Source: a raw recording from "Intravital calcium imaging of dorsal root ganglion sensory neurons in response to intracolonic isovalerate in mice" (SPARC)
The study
The authors image sensory neurons in the intact, surgically exposed L6 dorsal root ganglion of mice under isoflurane, with the spine stabilised, and deliver isovalerate (200 µM) into the colon through a rectal catheter. A separate group first receives alosetron, a 5-HT3 receptor antagonist, 10 minutes before isovalerate, to test for serotonergic signalling. Males and females are used.

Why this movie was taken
It is one of many recordings made to compare neuron activity at baseline and after isovalerate, with or without alosetron. This mouse is in the alosetron plus isovalerate group and has other files too (Image6, Image8). Which protocol step this file covers, and when or whether an enema is given during it, is not recorded. Single confocal channel: grey is GCaMP6s in NaV1.8 neurons, brighter when calcium rises. 494 frames, 0 to about 501 s, about 1 s apart; 1.66 µm per pixel. Lightly smoothed, gamma 0.7, one contrast for the whole movie, set separately for each movie, so brightness cannot be compared between movies. Movement is not corrected. The recording was not selected and may be uneventful.

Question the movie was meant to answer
Do sensory neurons in the ganglion change their calcium signal during the recording, and if so which ones, when and in what pattern?

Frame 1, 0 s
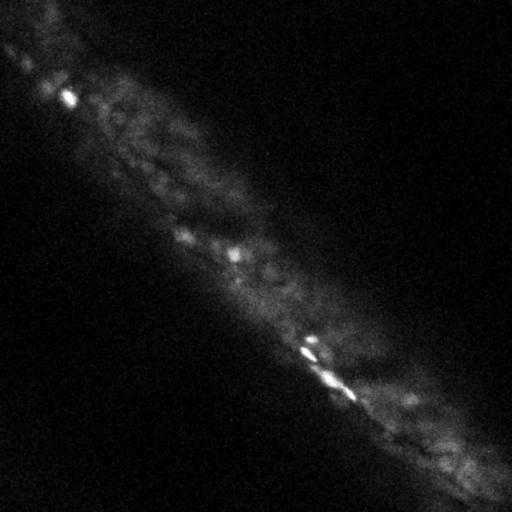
The L6 dorsal root ganglion houses the cell bodies of sensory neurons, a minority of which send an axon to the colon; the rest mainly serve skin, muscle and other pelvic organs. The NaV1.8 neurons carrying GCaMP6s are mostly nociceptors. When spikes from the periphery invade a soma, voltage-gated calcium channels open and GCaMP6s brightens, usually rising within a second or so and decaying over several seconds. In other work, isovalerate makes enterochromaffin cells of the gut lining release serotonin, which excites nearby afferent endings through 5-HT3 receptors. Alosetron blocks that step, so any surviving response would point to another route; whether either drug acts during this file is unknown.

At this moment most of the labelled neurons look quiet: packed, rounded somata show only faint GCaMP6s along the oblique strip of tissue, with some ring-like profiles consistent with indicator excluded from the nucleus. A few stand out, including one compact soma near one end, another mid-ganglion, and a chain of very bright, elongated profiles along one margin. These could be active cells, strong expressers, axon segments, or cells calcium-loaded by surgical damage. One frame cannot separate high calcium from high expression; only change over time can.

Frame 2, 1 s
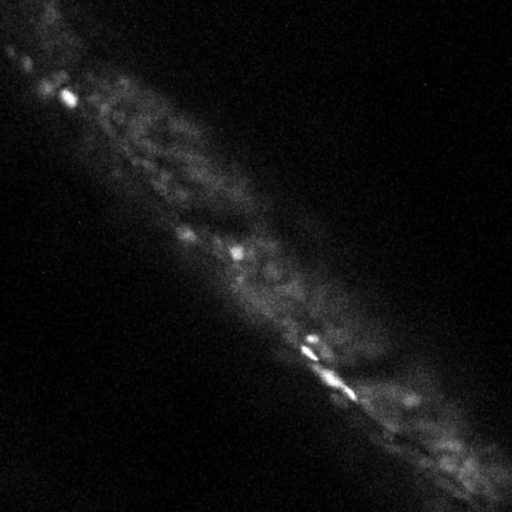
No neuron shows a clear calcium rise or fall over this second. The bright mid-ganglion soma and its dimmer neighbour keep about the same GCaMP6s signal but slide together by a fraction of a cell width, while the compact soma near the far end hardly moves. Because neighbouring cells shift together and the tissue deforms unevenly, this is probably breathing or pulse moving the ganglion under the anaesthetised animal. The slight sharpening or fading of faint somata fits cells moving through the focal plane better than firing.

The elongated profiles on the margin also stay bright. A single spike burst should begin to fade over seconds, so one second is too short to separate sustained calcium from strong expression or damage. For now, a believable response would have to brighten one soma while its neighbours hold steady.

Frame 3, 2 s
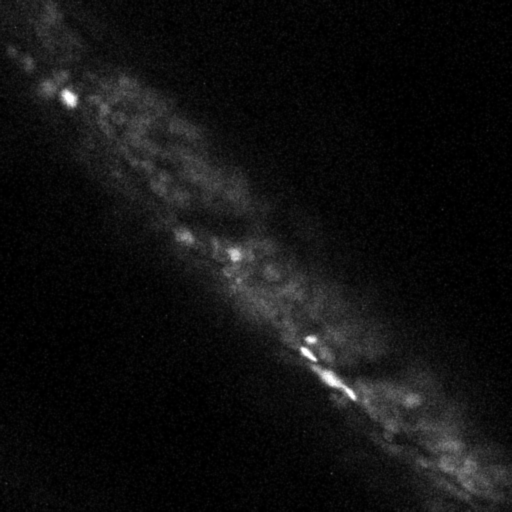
One small sensory neuron has probably just fired. Beside the bright mid-ganglion soma, a ring-like soma about 14 µm across brightens by roughly 80% within one second, while another small bright profile next to it keeps its GCaMP6s signal. A jump confined to one soma, with its near neighbour steady, is what a short spike burst produces when calcium enters through voltage-gated channels; the dark centre fits indicator excluded from the nucleus. A focal shift cannot yet be excluded, because the tissue is still flexing: the mid-ganglion soma and its dimmer neighbour have moved back together by a fraction of a cell, while the compact soma near the far end stays put. Whether the signal now decays over several seconds will decide.

The rest of the ganglion stays quiet. DRG cell bodies receive almost no synaptic input, and in control mice only about 8–10% of neurons were scored as spontaneously active (PMC11017743), so isolated events among silent neighbours are expected. Single spikes could still go undetected. The elongated profiles on the margin stay bright, which makes a brief burst just before recording a little less likely but does not rule out continuous firing.

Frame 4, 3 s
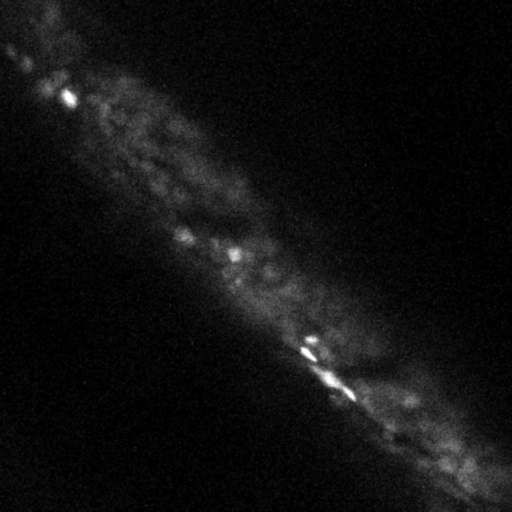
The small neuron beside the mid-ganglion soma is beginning to clear its calcium. Its ring-like outline, which jumped a second ago, has lost about a quarter of that rise, while the bright small profile next to it holds its GCaMP6s signal. A stepwise rise followed by a slower fall is the expected course after a short spike burst, as channels close and pumps and buffers remove calcium, so firing is now likelier than a focal shift for this cell. The ganglion is still flexing, and the slight blurring of several faint ring-like somata farther along fits that movement.

Just outside the marginal chain, a faint, blurred soma has also been losing signal over the last two seconds. It may be the tail of a transient that peaked before or near the start of recording, but its resting level is not yet known.

The elongated profiles on the margin and the small bright body next to them stay near the same high signal for a third interval. Strong expression, sustained calcium loading or tonic firing would all look like this, because spikes blend together at one frame per second.

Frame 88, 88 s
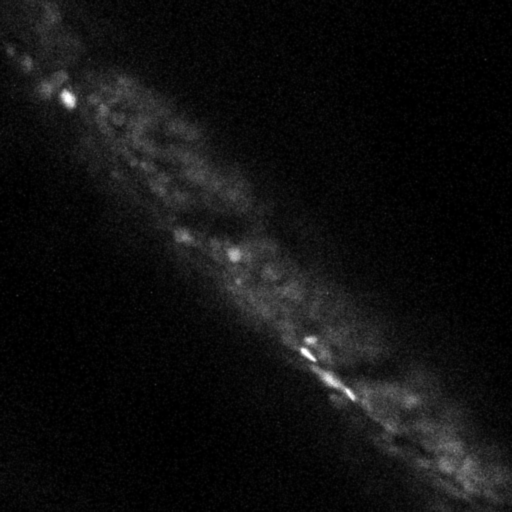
Several sensory neurons have fired during these 85 s, each on its own and most only briefly. The small soma tucked between the bright body and the marginal chain more than doubles its GCaMP6s signal at 15 s and falls back over several seconds; smaller rises follow near 48 s and about every 8–15 s from 61 s on. A soma in the far half of the ganglion doubles at the same 15 s and fires again at 82 s. A soma along the margin near the chain brightens at 25 s and takes over 10 s to settle, the faint soma outside the chain rises at 48 s, and an elongated profile at the chain's end doubles from about 48 to 58 s. The ring-like soma beside the mid-ganglion soma fires again at 79 s, and one beside the compact soma at 83 s. Rises within a second or a few, slower decays and steady neighbours fit spike bursts letting calcium in, then pumps and buffers clearing it. They are probably ongoing peripheral input or spontaneous firing; no stimulus is recorded.

Slow fading runs beneath this. The chain's thick part has lost about a third of its signal and the mid-ganglion soma's dimmer neighbour a quarter, against 10–20% in the compact soma, the mid-ganglion soma and the bright body. Much of the loss comes early. Bleaching probably contributes, but the uneven loss also allows focal drift or slow calcium clearance in the chain. Nothing shows an isovalerate response or its block by alosetron.

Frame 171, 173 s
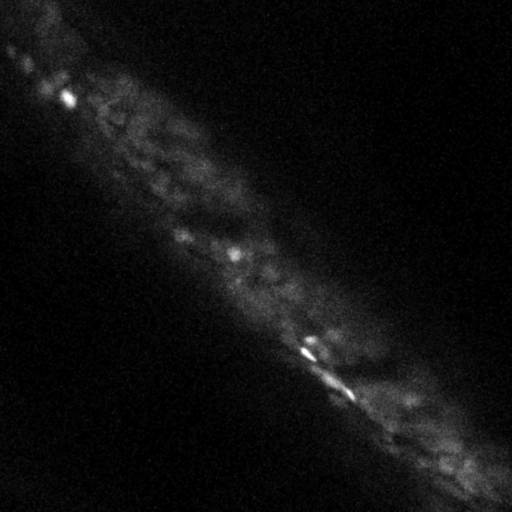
One sensory neuron is clearing calcium after a burst. This soma lies just inside the ganglion from the small bright body beside the marginal chain. Its GCaMP6s signal doubles between about 166 and 168 s, then falls in steps, so at 173 s it is still distinct but more than halfway back. The rise is confined to it while the bright body and the mid-ganglion soma hold steady, and the decay outlasts a movement cycle, so a spike burst is the likely cause.

Other neurons are active too. The faint soma outside the chain fires at about 102 and 167 s, 54 and then 65 s after its previous peaks, as if paced. The ring-like soma beside the mid-ganglion soma fires at 141 and 167 s, the far-half soma that fired at 15 and 82 s fires again at 166 s, and a neighbour of that cell begins a weaker, longer rise at about 167 s. The tucked soma gives repeated small transients. Several cells thus fire within seconds of one another near 167 s, but with this many repeating cells chance overlap is plausible.

The thicker part of the chain has dimmed further without any transient. Neither the neurons' target organs nor any link to isovalerate or alosetron can be inferred.

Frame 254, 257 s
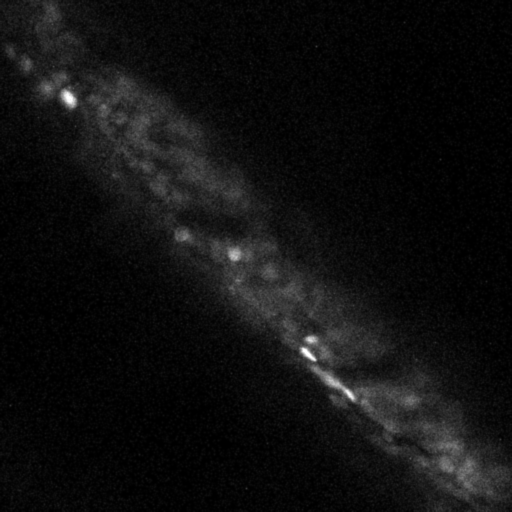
The neuron just inside from the small bright body is back at rest after a short run of activity. Following the 168 s burst, its GCaMP6s signal rises again at about 193 and 199 s, more weakly near 249 s, and then sinks into the surrounding haze. Repeated fast rises in one soma, while the bright body beside it keeps its signal, make spike bursts followed by calcium clearance likelier than a change of focus.

Neurons elsewhere continue to fire on separate schedules. The faint soma outside the marginal chain fires at about 229 s, 62 s after its last peak, so its rhythm of roughly one event a minute is holding. The ring-like soma beside the mid-ganglion soma fires near 239 s, the repeating far-half soma at 250 s, its neighbour at about 182 and 192 s, and another farther toward mid-ganglion at 207 s. The tucked soma keeps giving brief transients, the largest here at 238 s. A soma between the mid-ganglion cells and the chain brightens at about 255 s and is still settling.

The compact soma and mid-ganglion soma show no transient. Activity is spread across several neurons rather than recruited together, which suggests separate sources; it says nothing about alosetron.

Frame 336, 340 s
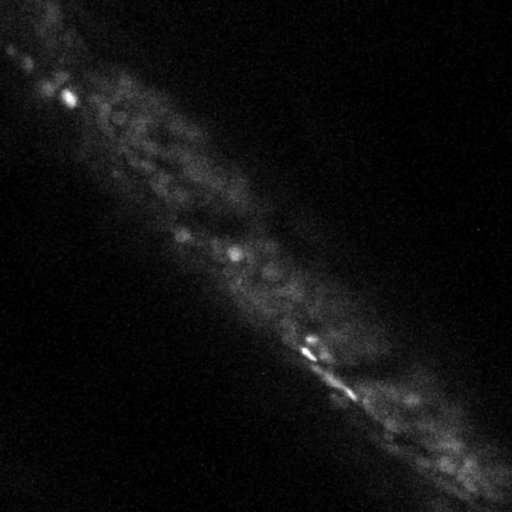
The small soma tucked between the bright body and the marginal chain is firing at this moment. Its GCaMP6s signal rises at about 335 s, returns to baseline by 338 s and jumps by roughly 40% at 340 s, while the bright body beside it stays steady. The brief gap fits two separate bursts with calcium cleared between them; these rises do not follow tissue movement, which repeats every few seconds and explains almost none of this cell's signal. It has fired similarly throughout the interval, at about 274, 283, 297 and 316 s.

Other neurons are also active. A previously quiet soma at the ganglion's far end, opposite the compact soma, more than doubles within one second at 272 s and decays over about five. The faint soma outside the chain fires at 297 s, 68 s after its last event, keeping its slow rhythm. The ring-like soma beside the mid-ganglion soma fires at 309 s, the repeating far-half soma at 327 s and its neighbour near 297 s. The soma just inside from the bright body stays at rest.

The chain's narrow segments stay bright and show no transient, which fits strong expression or sustained calcium better than intermittent firing. No stimulus is recorded, so this activity cannot be tied to the colon or to alosetron.

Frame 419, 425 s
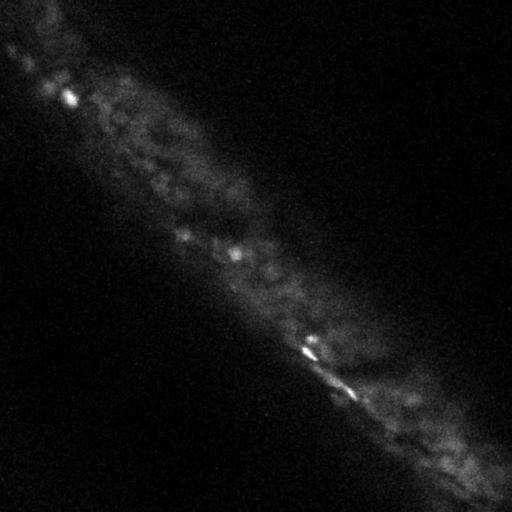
The small soma tucked between the bright body and the marginal chain is at rest between bursts. After the 340 s event it fires again at about 371 s, where its GCaMP6s signal rises by some 65%, and near 394 s, each time returning to baseline within seconds. The faint, hazy profile seen now is that baseline, so its dimness reflects calcium cleared after firing; focal drift is not needed to explain it.

The faint soma outside the chain fires at about 363 s, 66 s after its previous peak, so its roughly once-a-minute rhythm continues. The soma between the mid-ganglion cells and the chain fires at about 351, 359 and most strongly 406 s. A soma at the ganglion's far end, close to the one that fired at 272 s, brightens for the first time at about 402 s, doubling in two seconds and decaying over several. The neuron just inside from the bright body stays quiet.

The bright body, the chain's narrow segments, the compact soma and the mid-ganglion soma fade only slightly and show no transient. Single cells keep firing at different times, without a recruited group, in a mostly quiet ganglion. No target organ, isovalerate response or alosetron effect can be read from this.

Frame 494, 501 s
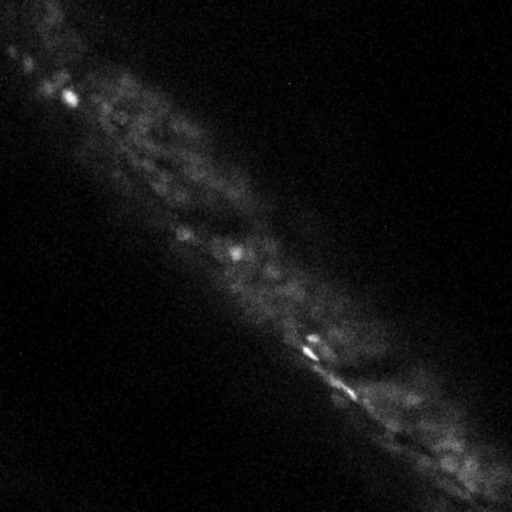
The strongest firing of the recording has just occurred in a neuron that had been silent. This large soma, about 24 µm across and near the end of the ganglion opposite the compact soma, gives a small transient at about 441 s. From 447 s its GCaMP6s signal climbs over some three seconds to about 3.6 times baseline, stays near that level until about 454 s and decays by 459 s. Smaller transients follow at about 471 and 496 s, and by 501 s it is close to rest. A climb and plateau of several seconds indicate a sustained spike train, with calcium entry outpacing clearance until firing stops; a focal shift would not leave the somata beside it unchanged.

Other neurons continue their own patterns. The faint soma outside the marginal chain fires at about 429 and 489 s, so its events remain about a minute apart. The ring-like soma beside the mid-ganglion soma gives a double event at about 443 and 448 s, the repeating far-half soma fires at 449 s, and the tucked soma near 431, 456, 471 and 493 s before settling.

The chain's thick part now carries about a quarter of its starting signal, while its narrow segments keep most of theirs. The large neuron's burst could be spontaneous or driven by its target organ; without a recorded stimulus it cannot be tied to isovalerate or alosetron.

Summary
NaV1.8 sensory neurons take in calcium when spikes invade their somata, brightening GCaMP6s until pumps and buffers clear it. Most somata stayed near rest for 501 s, but at least a dozen gave clear transients, spread along the ganglion and through the whole recording. Typical events rose within one to three seconds and decayed over several, while neighbouring cells held steady.

The cells had different habits. The soma tucked between the small bright body and the marginal chain fired about 25 times, irregularly, with a median gap near 16 s; its 15 s event was the largest. A faint soma outside the chain fired about once a minute, at 48, 102, 167, 229, 297, 363, 429 and 489 s. A ring-like soma beside the mid-ganglion soma and one in the far half repeated less regularly. The neuron just inside from the bright body burst at 168 s, with weaker events at 193, 199 and 249 s. Others fired once, including an elongated profile at the chain's end (48–58 s) and two far-end cells (272 and 402 s). The strongest burst came from a large far-end soma at 447–458 s.

The chain's thick part faded steadily to about a quarter of its starting signal, while the narrow segments, compact soma and mid-ganglion soma kept most of theirs.

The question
Yes. At least a dozen neurons changed their calcium: some repeatedly, one nearly periodically, several only once. Overlaps between cells within a few seconds were no more common than chance predicts, and activity neither built up nor died away, so no group was recruited. Tissue movement repeated every few seconds and does not match these events.

No enema time is recorded, so the activity cannot be assigned to isovalerate or alosetron. In earlier work intracolonic isovalerate activated 6.5% of neurons in males and alosetron reduced this (PMC13257258), but neurons in control mice also fire without a stimulus (PMC11017743). Small transients in faint or deeper cells could still be missed.

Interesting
1. The soma outside the chain fired at intervals of 54–68 s, and a cell in the same place did so in another recording from this mouse (Image6), about every 50 frames. It may follow a slow rhythm of an organ such as colon or bladder, or have its own pacemaker; the movie cannot tell. I am confident of the rhythm, not its source. Recording colonic and bladder pressure together with imaging, then applying lidocaine to the nerve, which silenced input from an inflamed paw in other work (PMC11017743), would separate these.

2. The large far-end neuron was silent for over 400 s, then gave the largest burst, after a small event 6 s earlier. This could be a delayed response, spontaneous firing or irritation. Confidence in the event is high, in its cause low. Time-stamped saline and isovalerate enemas would test it.

3. The chain's thick part lost far more signal than nearby bright structures, so uniform bleaching does not explain it. If these are injured axon pieces, slow calcium clearance or leakage of indicator is possible; axial focal drift is as likely. The fade began before the slow sideways drift of the tissue. Z-stacks, a calcium-insensitive marker and injury staining would help.

